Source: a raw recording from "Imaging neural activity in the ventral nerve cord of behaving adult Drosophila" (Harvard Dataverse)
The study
The authors open the dorsal thorax of adult flies to image the nerve cord and neck connective by two-photon microscopy while the tethered female moves on an air-supported ball. Moonwalker Ascending Neurons (MANs) run from nerve cord to brain; earlier artificial activation implicated them in backward walking.

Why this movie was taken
One of a set of trials recording native MAN activity during mostly spontaneous behaviour; not chosen for its content. Left: x-z cross-section of the neck connective in MAN>GCaMP6s; tdTomato. Cyan is GCaMP6s (calcium), red is activity-independent tdTomato, white is both. A dorsal and a ventral axon pair are labelled, but spots are not individually identified and may include other axons. Shifts or changes shared by both colours suggest tissue motion, which is not corrected. 0.104 µm/px horizontally; depth scale unknown. Right: infrared side view, yellow tint marking movement, black where video is missing (it covers 0.8-245.4 s). 300 frames, 0.821 s apart, each the mean of two scans with one behaviour snapshot, so steps and walking direction are not resolved. Air puff at 229.5 s. No control.

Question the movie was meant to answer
Does calcium in the labelled axons change over the trial, in which spots, and how does any change relate to the fly's movements?

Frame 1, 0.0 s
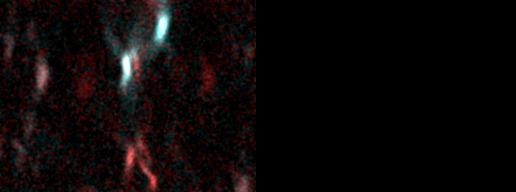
The neck connective carries axons between the fly's ventral nerve cord and brain, and this cross-section cuts across them. Moonwalker Ascending Neurons send axons headward through it, one pair dorsal and one ventral, so they can report on the state of the leg and body circuits to the brain. Forced activation of these cells has implicated them in backward walking; this trial asks when they are active on their own, in a tethered fly free to move on a ball, with an air puff near the end. When an axon fires, calcium enters through voltage-gated channels and GCaMP6s brightens, then fades over a second or more, so brief bursts would blur together. tdTomato reports how much labelled axon is in the plane, whatever its activity.

At the start, two compact profiles near the middle of the connective already carry strong GCaMP6s signal, the outermost with relatively little tdTomato. A forked structure deeper near the midline, and fainter profiles to the sides, are mainly tdTomato or mixed. This could mean higher calcium in the two bright profiles, but different indicator expression would look the same, so a single frame cannot show firing. The fly's behaviour is not yet recorded, leaving its movement unknown.

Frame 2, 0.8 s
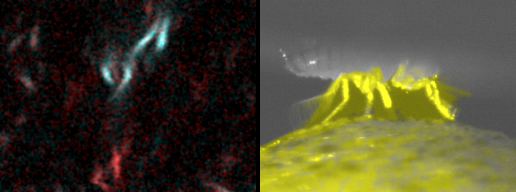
The fly is probably moving its legs against the ball as the video begins: movement marking covers the legs and the ball surface, although this first video frame may lack a proper earlier image for comparison. Walking direction cannot be read.

At the same time the neck connective shifts and distorts. The compact GCaMP6s-rich profiles become slanted and partly doubled, and the deeper tdTomato-rich fork and the lateral profiles are displaced too. Because both markers move, the likely cause is mechanical: leg and body effort probably pulls on the nerve cord and neck, and averaging two scans can show the same axon in two positions.

GCaMP6s in the bright axons is spread out rather than clearly stronger, so this interval gives no sound evidence of a calcium rise. A modest change in firing could be hidden by the tissue motion, and the deep fork still shows little GCaMP6s.

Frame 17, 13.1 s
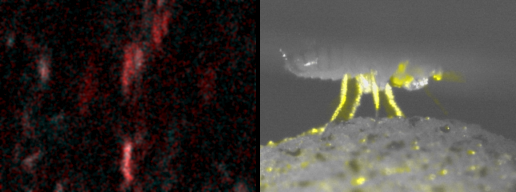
The two bright axon profiles, probably the dorsal MAN pair, lose most of their calcium signal over this interval. They are still GCaMP6s-rich at 4.9 s, intermediate at 6.6 s and mainly tdTomato by 9-11.5 s. Their tdTomato persists as they shift and stretch, so the axons have not simply left the plane. This supports high calcium at the start and argues against the earlier alternative that expression differences alone explained the bright profiles.

The fall has a time constant of about 2-3 s, so firing probably stopped or wound down near 5 s while calcium was pumped out; slow clearance after an earlier burst is also possible. What drove the activity preceded the recording.

The fly keeps moving its legs, with the ball turning, through 12.3 s, then stands nearly still at 13.1 s. Calcium therefore drops before movement stops, so these axons do not simply report leg movement.

The deep fork behaves differently: still tdTomato-dominated, it gains GCaMP6s at 9.0-12.3 s, about twice its earlier balance, just as the dorsal pair fades, then loses some as the fly stops. Its tdTomato does not brighten in step, so displacement alone is unlikely. The deeper axons, possibly the ventral pair, probably had a separate, weaker calcium rise.

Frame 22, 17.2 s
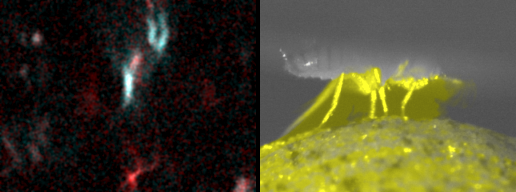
Calcium rises again in the two axon profiles taken to be the dorsal MAN pair, this time as the fly starts moving. At 14.0 s both are still tdTomato-dominated, with movement mostly confined to the head end, probably a foreleg. By 14.8 s the legs are sweeping and the ball is turning, and GCaMP6s has begun to climb in both; it dominates by 15.6 s and stays strong through 17.2 s as movement continues. tdTomato does not rise in parallel, so tissue motion, though it bends and doubles the profiles, cannot easily explain the change.

The pair probably fires in a shared burst that lets calcium in and carries a movement-related signal to the brain. Movement and calcium appear within one sampling interval, so which leads is unresolved. With the earlier fall during continued movement, this fits movement onset or a particular action better than movement itself. The deep fork stays tdTomato-rich, as does a strand beside one active axon, so the rise is selective.

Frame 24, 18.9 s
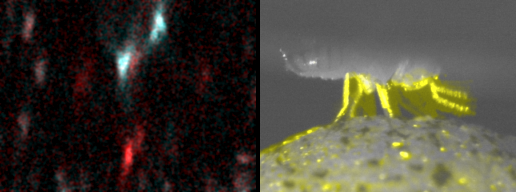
The dorsal axon pair, probably the MANs, keeps its calcium high while the fly's activity shifts from turning the ball toward moving its forelegs. GCaMP6s still dominates both profiles at 18.9 s, with no clear further rise or fall. Ball movement, widespread at 17.2 s, has fallen sharply, and by 18.9 s two leg segments extend forward off the ball at the head end. They could be both forelegs or one leg caught at different positions, so grooming is possible but not established.

Continued firing could sustain this calcium, or GCaMP6s may still be reporting the earlier burst, since two samples are short relative to its decay. The signal therefore need not track ball speed.

The deep structure stays tdTomato-rich as it lengthens and shifts in the same direction as the active axons, which points to the whole connective moving. The active axon that was doubled is now a single profile, so less motion within each sample is likely; the lateral profiles show no separate calcium rise.

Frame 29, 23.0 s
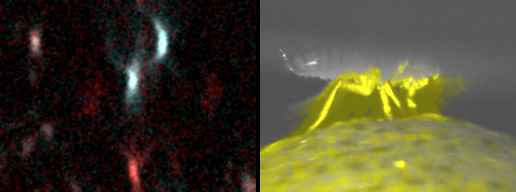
The probable dorsal MAN pair goes through a second calcium cycle: calcium falls while the ball is still, then rises again as the fly resumes vigorous leg movement. GCaMP6s still dominates both axons at 19.7 s, although the ball has nearly stopped and only the forward-extended forelegs move strongly. By 21.3 s both profiles are mixed or tdTomato-leaning. The outer one is then a single compact profile, so smearing by tissue motion cannot easily explain its shift in balance.

The delayed fall makes residual calcium from the earlier burst the likelier reading at 18.9 s, and foreleg movement alone evidently did not sustain it. At 22.2 s the legs sweep and the ball turns, but calcium has only stopped falling; by 23.0 s GCaMP6s is strong in both axons. Signal thus builds after movement is evident, though slow indicator kinetics could hide earlier firing. This repeats the link to movement onset.

The deep structure stays tdTomato-rich. Its faint GCaMP6s is weakest while the fly stands, around 20-21 s, and is two to three times stronger by 23.0 s, so its axons may also become less active at rest.

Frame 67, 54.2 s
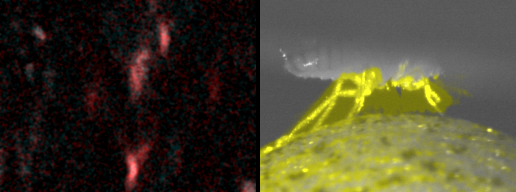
The probable dorsal MAN pair first holds high calcium for several seconds of movement, then drops to low calcium with two brief bursts, both axons changing together. GCaMP6s stays dominant from 23.0 to about 29 s, then fades to tdTomato dominance by 33-37 s. Both axons brighten at 37.8 s, peak at 38.6 s and are low again by 43.5 s. They brighten again at 48.4-49.2 s, peak near 50 s and are low at 54.2 s. Each rise takes a sample or two and each decay several seconds, as expected when a short burst of firing is followed by calcium clearance. tdTomato persists in the low states, so the axons have not left the plane. Common input in the nerve cord would explain the shared timing.

Movement alone does not set this calcium: the legs sweep and the ball turns throughout, and neither burst follows a full stop. The second begins as the forelegs reach forward off the ball and ball movement dips slightly, so a particular action or step change is possible.

The deep structure remains tdTomato-leaning but gains GCaMP6s at about 30-39 s and clearly at 49.2-52.5 s, with no parallel tdTomato change, suggesting weaker calcium rises only partly matching the dorsal ones.

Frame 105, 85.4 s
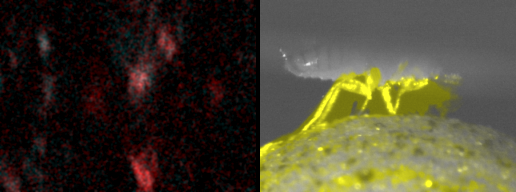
The probable dorsal MAN pair stays at low calcium for about 15 s while the fly keeps moving, then has a small shared rise followed by a strong one. tdTomato dominates both profiles from 55 to 70 s. Calcium rises modestly at 71.4 s and is fading again by 74.7 s. At 76.3 s GCaMP6s abruptly dominates both axons, stays high to about 78 s, and decays through 80.4 s until tdTomato leads again by 82-85 s. The fast rise and slow decay fit a short burst of firing followed by calcium clearance. Motion doubles the profiles at 64.8 s without a similar shift in balance, so displacement alone is unlikely to explain it.

The legs move and the ball turns in every sample, so calcium does not track movement strength. Both rises come with a brief thinning of ball movement, at 70.6 and 76.3 s, and could belong to a momentary slowing, push or change of direction. A similar thinning at 65.7-66.5 s brings no rise, so slowing alone is not enough.

The deep structure gains GCaMP6s more slowly, peaking at 80.4-81.2 s as the dorsal pair fades, while its tdTomato does not rise in step. Its axons probably have their own weaker, later calcium rise.

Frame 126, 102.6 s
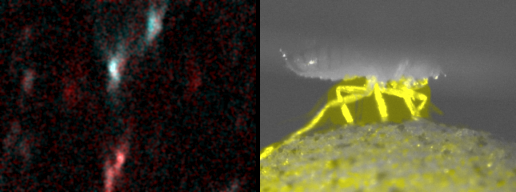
The probable dorsal MAN pair fires in two shared episodes, the second stronger and coinciding with a change in leg posture. tdTomato dominates both axons from 85.4 to 93.6 s. Calcium begins to climb at 94.4 s, GCaMP6s leads in the outer axon and matches or exceeds tdTomato in the inner one at 95.2-96.0 s, and both fade by 100.1 s. They rise again from 101.8 s, and GCaMP6s dominates at 102.6 s. The profiles are doubled at both 93.6 and 96.8 s, yet only the later sample is GCaMP6s-rich, so tissue motion alone is unlikely to explain the rise.

The fly moves its legs throughout, and the ball turns extensively at 91.1 and 93.6 s while calcium stays low, so sustained walking-like movement again fails to raise it. Ball movement thins briefly at 94.4 s, as the first rise begins, but an even deeper lull at 91.9 s brings no rise. At 102.6 s the forelegs are no longer reaching forward but are bent under the body, and the connective has shifted sideways as a whole. The stronger burst probably accompanies this particular action, perhaps pushing or a change in walking, though direction is unresolved. The deep structure gains some GCaMP6s in both episodes but remains tdTomato-rich.

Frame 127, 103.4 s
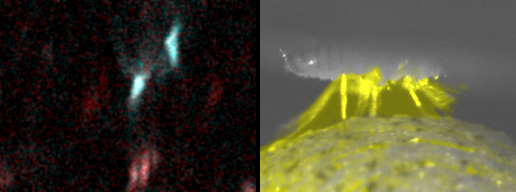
Calcium climbs further in both axons of the probable dorsal MAN pair, so the burst seen at 102.6 s is still building or being sustained. GCaMP6s now fills the outer axon, which was mixed with tdTomato along one flank a sample earlier, and the inner axon's bright core is longer. Better overlap of the two markers after tissue motion could remove that mixed flank, but probably not strengthen GCaMP6s in both axons. Continued firing is likely, although GCaMP6s also takes time to reach its peak after a brief burst.

The fly's legs sweep vigorously while the ball turns, with surface marks drawn into streaks, and the forelegs are no longer folded under the body. High calcium thus outlasts that posture, which therefore may have accompanied the burst's start without being needed to maintain it. Both axons and the deep structure shift sideways together, so the connective is moving; the deep structure doubles but stays tdTomato-rich, without a comparable rise.

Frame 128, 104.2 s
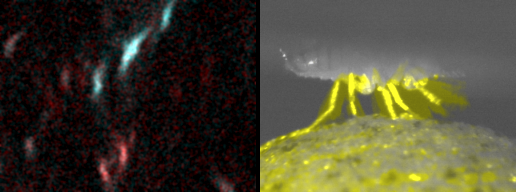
The probable dorsal MAN pair keeps its calcium high through a large jolt of the neck connective, and GCaMP6s still dominates over tdTomato. Three GCaMP6s-rich profiles now lie in a slanted row, but recruitment of a third axon is not the likeliest explanation. If the connective moved between the two averaged scans by nearly the spacing of the axons, the inner axon in one scan would overlap the outer axon in the other. That would make the middle profile largest and brightest and the end ones dimmer, as seen here. Brightness of single profiles therefore cannot show whether calcium is still rising.

The deep structure also shifts and splits but remains tdTomato-rich, so the selective signal survives the movement. Small mixed profiles to the sides are probably displaced into view rather than newly active.

The fly's legs are still moving, although ball marks are now discrete spots rather than streaks, perhaps because the ball has slowed. Continued firing or slow GCaMP6s decay could sustain the signal.

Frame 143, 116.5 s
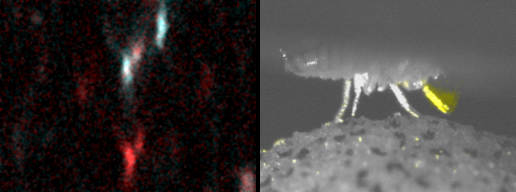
The probable dorsal MAN pair sustains high calcium for about 12 s, from 102.6 to 114.9 s, and begins to lose it only as the fly stops. GCaMP6s dominates both axons in every sample to 114.9 s while the legs sweep and the ball turns, although less by 114.9 s. That is too long for the decay of one brief burst, so the axons probably kept firing or fired repeatedly.

At 116.5 s the ball and most legs are nearly still and one foreleg moves off the ball. Both axons remain GCaMP6s-rich but look more mixed, the inner one most clearly, consistent with calcium starting to clear. This repeats the earlier fall after stopping, yet movement with low calcium before 96 s still argues for a particular action.

At 106.7 and 110.0 s each axon appears twice with matching offsets, supporting displacement rather than recruitment at 104.2 s. The deep structure stays tdTomato-rich.

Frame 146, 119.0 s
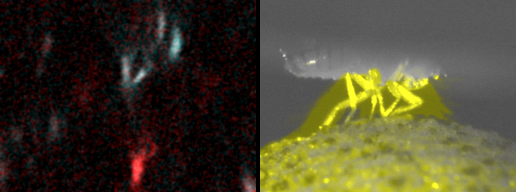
The probable dorsal MAN pair finishes winding down while the fly stands, then apparently begins a new calcium rise as it launches into vigorous movement. By 118.2 s both axons are mixed, the inner one leaning toward tdTomato, so calcium probably kept clearing after firing slowed. Over the same period the foreleg settles and the fly stands nearly still at 117.4 s, with only slight leg and ball movement at 118.2 s.

At 119.0 s the legs are flexed and sweeping, the ball turns, and GCaMP6s regains dominance, most clearly in the outer axon. Each axon now appears twice, probably because the connective jumped between the averaged scans. One copy of each lies near its earlier position and still looks mixed, while the displaced copy is richer in GCaMP6s. This could capture calcium rising within the sample, although motion makes that tentative. The deep structure stays tdTomato-rich. A rise at movement onset fits the earlier restarts, but one sample cannot show whether it will persist.

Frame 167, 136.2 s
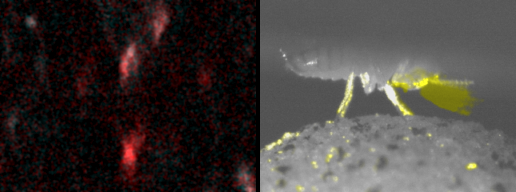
The probable dorsal MAN pair stays active through a series of shared calcium rises and dips, then loses calcium from just before the fly stops. The rise begun at 119.0 s was real but brief: GCaMP6s stays dominant through 120.6 s and both axons are mixed by 121.5 s. It climbs again from 122.3 s to a strong level at 124-128 s, fades to a mixed state by 130.5 s, partly recovers at 132.2 s and falls from 133.0 s.

The strong rise follows a lull at 122.3-123.1 s, when ball movement thins and the forelegs reach forward off the ball, so it may belong to a restart or particular action. The legs sweep and the ball turns extensively from 128.0 to 133.8 s, yet calcium wanes overall, so firing probably declined during continued movement. This again favours a particular action or phase over walking itself.

The ball slows at 134.6 s. By 136.2 s tdTomato dominates both axons while the fly stands on a nearly still ball, with movement mainly at the head and forelegs. As at 19-21 s, foreleg activity alone does not keep calcium high. The deep structure stays tdTomato-rich, and its weak GCaMP6s also dwindles as the fly comes to rest.

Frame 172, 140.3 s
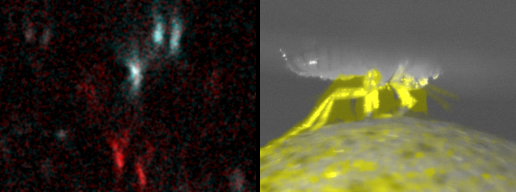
The probable dorsal MAN pair switches from low to high calcium within one sample of the fly launching into fast movement. Through 138.7 s the fly stands on a still ball with movement confined to the head and forelegs, and tdTomato dominates both axons, so several seconds of foreleg activity do not raise calcium. At 139.5 s the legs step and the ball starts turning, yet both axons remain tdTomato-leaning, at most slightly more mixed. By 140.3 s GCaMP6s dominates both while the hindlegs stretch far back and ball marks blur, as at 103.4 s.

The axons probably begin a shared burst at or just after movement onset. The visible lag could reflect later firing, perhaps tied to this faster action, or indicator delay, and 0.8 s sampling cannot separate these.

The connective jolts too: the outer axon and deep structure each appear doubled. The deep copies stay tdTomato-rich, so motion alone cannot explain the selective rise.

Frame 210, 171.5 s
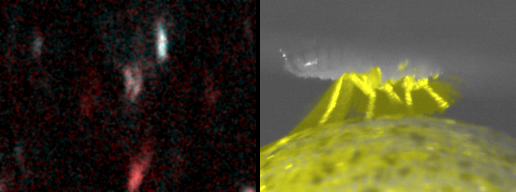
The probable dorsal MAN pair keeps calcium mostly high from 140.3 to about 161 s, but in repeated rises rather than one steady plateau. Both axons dim to a mixed or tdTomato-leaning state at 147.7 and 152.7 s, then recover at 149.4 and 154-160 s. The axons therefore probably fired in successive bursts. From 161.7 s calcium decays over about 3-4 s, and tdTomato dominates by 165-168 s. A further brief burst begins at 169.9 s, peaks at 170.7 s and is already fading at 171.5 s.

The fly's legs sweep and the ball turns through these changes, including 166.6 s, so calcium collapses without a visible stop. The new rises begin near brief dips in ball movement at 148.5, 153.5 and, slightly, 169.9 s, which again favours a particular action, such as a momentary slowing, push or turn, over walking itself.

The two axons co-vary but do not match: the inner one usually carries less GCaMP6s for its tdTomato, clearly at 151.0 and 171.5 s. Weaker activity or lower indicator content could explain this, and motion splits the inner profile at 171.5 s.

The deep structure stays tdTomato-rich but becomes more mixed at 150-152 and 158-160 s, probably a weak calcium rise. A faint GCaMP6s haze to one side of it is too weak to call activity.

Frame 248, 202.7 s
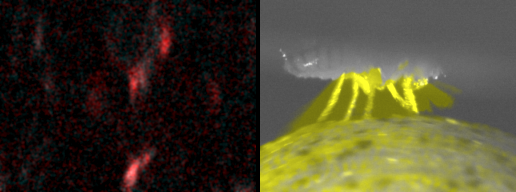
The probable dorsal MAN pair loses calcium, fires one more strong shared burst, then goes quiet for about 20 s while the fly keeps moving vigorously. tdTomato dominates both axons by 174.8-176.5 s. At 178.1 s GCaMP6s suddenly dominates both, peaks at 178.9 s and has largely decayed by 182.2 s, when the axons still look slightly mixed. The jump within about a second and the fall over a few seconds fit a short burst followed by calcium clearance. From 183 to 202.7 s tdTomato dominates in every sample, apart from a slight rise near 185 s; it persists, so the axons are still in the plane and firing probably stayed low.

Just before the burst, at 177.3 s, ball movement thins and the forelegs extend forward off the ball; at 178.1 s the legs sweep and the ball turns again. The burst may accompany this restart or an action such as pushing. The legs then keep sweeping during the quiet stretch, and ball marks blur at 202.7 s with calcium low, so fast movement itself does not drive the signal.

The deep structure is more mixed from 174 to 184 s, peaking as the dorsal pair fades, then mostly returns to weaker GCaMP6s. This suggests a weak, partly independent calcium rise rather than displacement.

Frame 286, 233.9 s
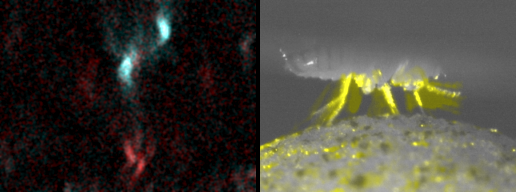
The probable dorsal MAN pair ends about 45 s of low calcium with a strong shared rise that begins within about a second of the air puff at 229.5 s. tdTomato dominates both axons from 202.7 to 229.0 s, though the fly's legs sweep and the ball turns throughout, so ongoing movement again fails to raise calcium. Both axons are slightly more mixed at 229.8 s, clearly GCaMP6s-richer at 230.6 s, and continue upward to the strongest balance of the trial so far at 233.1 s. By 233.9 s they are still GCaMP6s-dominated but slightly past the peak. The deep structure stays tdTomato-rich with little change, so tissue motion cannot easily explain this selective change. The gradual climb over several samples points to continued or repeated firing.

The fly changes its behaviour in the same samples: ball movement drops from 229.8 s, and at 230.6 s the forelegs are drawn in and bent under the head. The puff probably triggered firing, directly through sensory input or through this reaction, and the two begin too close together to separate. With one puff, no control and earlier spontaneous rises, coincidence remains possible.

At 233.9 s ball movement is sparse and a foreleg extends off the ball while other legs still move. A faint GCaMP6s haze beside the axons could be finer labelled processes or scattered light.

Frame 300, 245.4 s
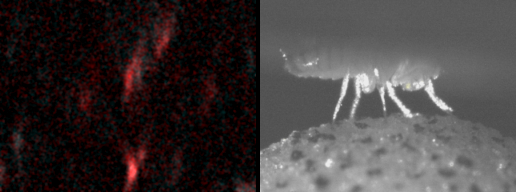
The probable dorsal MAN pair holds high calcium after the puff until the fly stops walking-like movement, then winds down over about 4-6 s. GCaMP6s dominates both axons through 238.0 s while the legs sweep and the ball turns, so continued or repeated firing now looks likelier than a signal merely left over at 233.9 s.

By 239.7 s the ball is nearly still and only the head and forelegs move strongly. Both axons are still GCaMP6s-rich, but the inner one is more mixed. Both are mixed by 241.3 s, despite ongoing foreleg movement, and tdTomato dominates by 243.8 s as the fly stands still. Firing probably dropped near the stop and calcium was then cleared.

Here calcium falls after stopping, unlike the falls during movement, so stopping can accompany the decline but is not required. The haze beside the axons fades with them, which fits related fine processes or scattered light. The deep structure stays tdTomato-rich. At 245.4 s the inner axon stretches without a GCaMP6s rise, although the fly is still.

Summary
Moonwalker Ascending Neurons carry nerve cord signals through the neck to the brain. When their axons fire, calcium enters and GCaMP6s brightens relative to tdTomato. Two axons, probably the dorsal MAN pair, rose and fell together throughout. Calcium was high at the start, low by 9 s, and high again from about 15 to 31 s with a dip near 21-22 s. Short bursts followed, peaking near 38.6, 50, 77 and 96 s, with a smaller one at 71-72 s. Longer active periods ran from 102.6 to 117 s, 119 to 133 s and 140 to 161 s, the last two with clear dips, so firing probably continued or repeated. Further brief bursts peaked at 170.7 and 178.9 s. Calcium then stayed low from about 183 to 229.0 s although the fly kept moving, climbed within about a second of the air puff to the trial's highest level at 233.1 s, and was gone by 243.8 s as the fly stood still. The deeper structure stayed tdTomato-rich but showed weaker GCaMP6s rises of its own.

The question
The movie answers this partly. Calcium clearly changes in the two probable dorsal axons: GCaMP6s dominates at 0.0, 23.0, 103.4 and 140.3 s, while tdTomato dominates at 245.4 s with the axons still in the plane. The deep structure, possibly the ventral pair, gains GCaMP6s without matching tdTomato at 9-12, 49-52, 80-82 and around 174-184 s, sometimes as the dorsal pair fades, and is weakest while the fly stands. The lateral profiles show no convincing rise. Several dorsal rises accompany movement onset (14.8, 22.2-23.0, 119.0, 139.5-140.3 s), and most during ongoing movement begin near a brief thinning of ball movement (70.6, 76.3, 94.4, 122.3, 148.5, 153.5, 177.3 s). Calcium falls after some stops (116.5-118.2, 238.8-243.8 s), yet it also falls during movement (161.7-166.6 s) and stays low through it (183-229 s). Movement is therefore not sufficient; a particular action is likelier. Work on these cells in other flies found them most active during ball pushing and backward walking, and less so in forward walking [PMC10076225], which would fit, but direction is unresolved here. The puff probably evoked the last rise, though one puff cannot prove it.

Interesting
First, the two axons change together in every episode, suggesting shared input or coupling. I am confident of the co-variation, not of its cause. The inner axon carries less GCaMP6s for its tdTomato in nearly every high-calcium sample, perhaps through weaker firing, less indicator or a tdTomato-rich strand beside it. Motion-corrected fast imaging, then paired recordings or gap-junction knockdown, would test this.

Second, calcium rises during movement tend to begin at momentary lulls in ball movement, as if the pair signals a restart, push or reversal rather than walking. Confidence is moderate: other lulls (65.7-66.5, 91.9 s) bring no rise, and the pattern was noticed after the fact. Calcium traces aligned to measured ball rotation, with scoring of pushing, backward steps and proboscis extension, would test it; repeated puffs with sham trials would test sensory drive.

Third, the deep structure has weaker calcium rises that sometimes lag the dorsal pair or occur without it. In the same fly's next recording it shows one much larger rise, so it can respond. Confidence is moderate that the calcium change is real, low that these are the ventral MANs. Labelling each pair separately and relating its calcium to rest and walking would separate their roles.

